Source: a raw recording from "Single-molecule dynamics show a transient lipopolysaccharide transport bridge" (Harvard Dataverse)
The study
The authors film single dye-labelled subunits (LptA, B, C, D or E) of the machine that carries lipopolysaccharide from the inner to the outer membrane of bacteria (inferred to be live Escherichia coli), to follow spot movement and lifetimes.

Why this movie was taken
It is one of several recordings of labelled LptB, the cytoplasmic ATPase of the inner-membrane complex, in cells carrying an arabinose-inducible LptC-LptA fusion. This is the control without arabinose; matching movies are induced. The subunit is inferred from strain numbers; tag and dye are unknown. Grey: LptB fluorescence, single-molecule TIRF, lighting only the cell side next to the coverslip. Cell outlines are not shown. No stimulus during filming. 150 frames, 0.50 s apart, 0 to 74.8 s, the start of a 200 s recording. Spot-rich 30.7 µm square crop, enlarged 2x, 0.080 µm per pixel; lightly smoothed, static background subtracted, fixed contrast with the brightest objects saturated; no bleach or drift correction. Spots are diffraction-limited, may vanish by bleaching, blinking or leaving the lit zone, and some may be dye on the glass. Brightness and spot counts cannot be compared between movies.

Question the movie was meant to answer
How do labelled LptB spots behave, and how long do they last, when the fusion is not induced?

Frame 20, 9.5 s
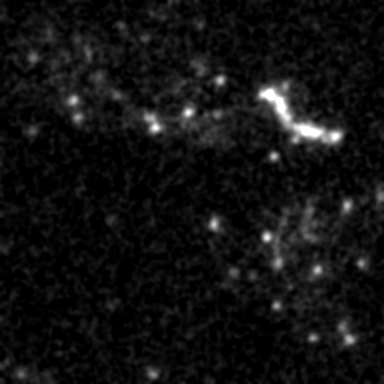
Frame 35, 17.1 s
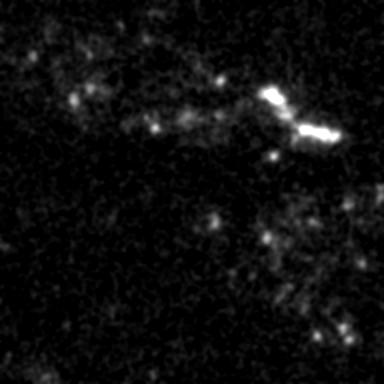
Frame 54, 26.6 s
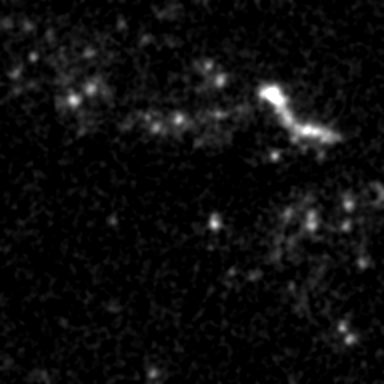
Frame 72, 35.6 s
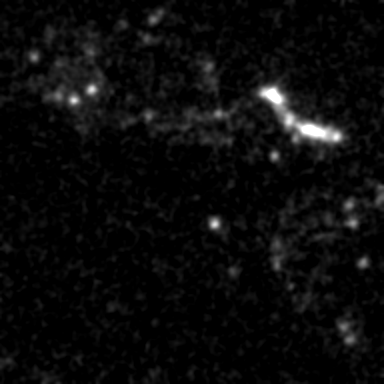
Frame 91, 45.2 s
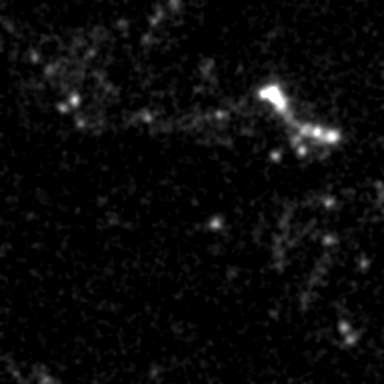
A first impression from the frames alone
One LptB appears to leave a held site, move for about a second and be held again about 0.8 µm away. Seen: a spot present from the start broadens into haze at 17.1 s. By 17.6 s a sharp spot stands about 0.8 µm away with most of the local light kept. That site empties after about 21 s and is lit again from 25.6 to about 30.1 s. Known: bleaching would remove the light, whereas a complex that loses its link to the outer membrane should diffuse in the inner membrane. Inference: a bridge opened and the same LptB was recaptured at another outer-membrane partner, so one complex could serve several export sites in turn. A swap between two molecules is possible at 0.5 s sampling.

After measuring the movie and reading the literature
A held LptB spot appears to relocate once
In one event in one bacterium, a fluorescent spot of the lipopolysaccharide-export motor LptB sat still for 17 seconds, blurred for one frame with most of its light kept, and a still spot then stood about 0.9 micrometres away, as expected if one complex let go and was caught again.

The tests this claim most needs could not be run: LptD in a second colour, faster frames, and fixed cells. One that could, the same sequence elsewhere with light kept between sites, failed: 0 of 3 clean candidates in 5 other movies. What follows is one event in one cell.

LptB is the motor of the inner-membrane complex that sends lipopolysaccharide outward. If the protein bridge to the outer membrane opens and closes, motors should alternate between being held and drifting. The first reader saw one spot do this and be held again.

What is seen is sound. A spot stays at A for 34 frames while B, 0.89 µm away, is dark; A dims in frame 34, and by frame 36 the only sharp spot of the two is at B. Between them, frame 35 shows one elongated blob. A one-blob model fits better than two fixed spots (13.6 v 24.6), whereas simulated swaps favour two spots. With a different background the preference narrows (17.0 v 21.0), and retained light is 0.69 rather than nearly all. Plain disappearances in this movie keep a median 0.21 (90th percentile 0.41, n=13). Neighbours do not move. I put a single moving emitter at about 75%; a bleach with a passing second molecule is the main rival, helped by A being brighter than B.

Processing is unlikely to have made it. Smoothing, enlargement and clipping act on every frame, while neighbouring spots stay sharp in frame 35; static background subtraction cannot create a one-frame blob. The half-second sampling does average the motion, so the path is unseen, and projection of a curved cell makes 0.89 µm a minimum. The crop shows only spot-rich regions, so no rate follows.

The return at B is weaker. It darkens for frames 44-50 and relights 0.06 µm away, with light partly kept and then nearly absent. A blink, an excursion or a newcomer are all possible.

Loose pair counts exceed chance (34 v 15.4), but mainly in crowded movies, and this movie alone does not (p 0.27). I no longer count this as support.

The cause is untested. Outer-membrane linkage can hold an inner-membrane protein: the nearest paper opened shows it for TolA. But TonB confinement has been put down to peptidoglycan. The source paper could not be opened; its collection title already says the bridge is transient, so recapture is expected. What remains is a single suggestive example of LptB moving between two held sites, with both sites unidentified.

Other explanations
1. Two molecules: A bleaches or leaves while another drifting molecule is between the sites and is captured at B. For: 0.5 s sampling, haze in this cell, A brighter than B, pairs elsewhere pass through darkness. Against: frame 35 is not two sharp spots, light largely kept. About 20%.
2. Blinking at two fixed sites: requires anticoincidence and gives no intermediate blob. About 4%.
3. Stage or focus jump, repeated frame: excluded. <1%.
4. Same molecule, but held by something other than an Lpt bridge (confinement, clustering, sticking): fits every pixel, untested. About 30%.
5. B's gap: blink, excursion or replacement; undecided.

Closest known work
Nearest opened: PMC5852019 (passages). TolA in the E. coli inner membrane moves freely and, in TIRF tracking, becomes restricted when joined across the envelope to colicin-bound outer-membrane proteins. Same: outer-membrane linkage holds an inner-membrane protein. Differs: Tol-Pal, comparison between conditions; no single hand-over in the passages read. Left as new: one LptB spot that appears to pass from one held site to another.
PMC10842706 (source, could not be opened): same data; title says transient bridge.
PMC5147803 (opened, passages): TonB confinement, tentatively ascribed to peptidoglycan; supports a non-bridge rival.
PMC12498426 (opened, passages): Lpt domain contacts called transient; in vitro.
PMC11458178, PMC12738788, PMC10794137, PMC13742822: opened by search words only, nothing relevant beyond citation of the source.
PMC12153297 (not opened): B. subtilis flagellar basal bodies mobile, then immobilised.

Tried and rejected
- Pair counting at 0.3-1.1 µm: larger excess (13 v 4.9, main), but mostly in the saturated chain or a few pixels apart, so set aside.
- Pairs at 0.56-1.1 µm over 6 movies: 34 v 15.4 by time-shuffling, but the excess is in the two crowded movies and weakly in other6 (2 v 0.3, p 0.03); main p 0.27, other2 p 0.85, other7 p 0.49. Only 4 of 17 further-filtered pairs pass the darkness test, so the excess is not evidence of hops.
- Smaller light loss in gaps (0.057 v 0.116, p 9e-5, n=22 v 308): mostly from crowded movies, and not upheld in the clean candidates. No longer used as support.
- Conserved light is not specific everywhere: 10 of 135 plain disappearances keep at least 0.8 in the next frame, 9 of them in crowded movies.
- Induced v uninduced rates: not comparable.
- Light at A in frames 128-129: too brief.

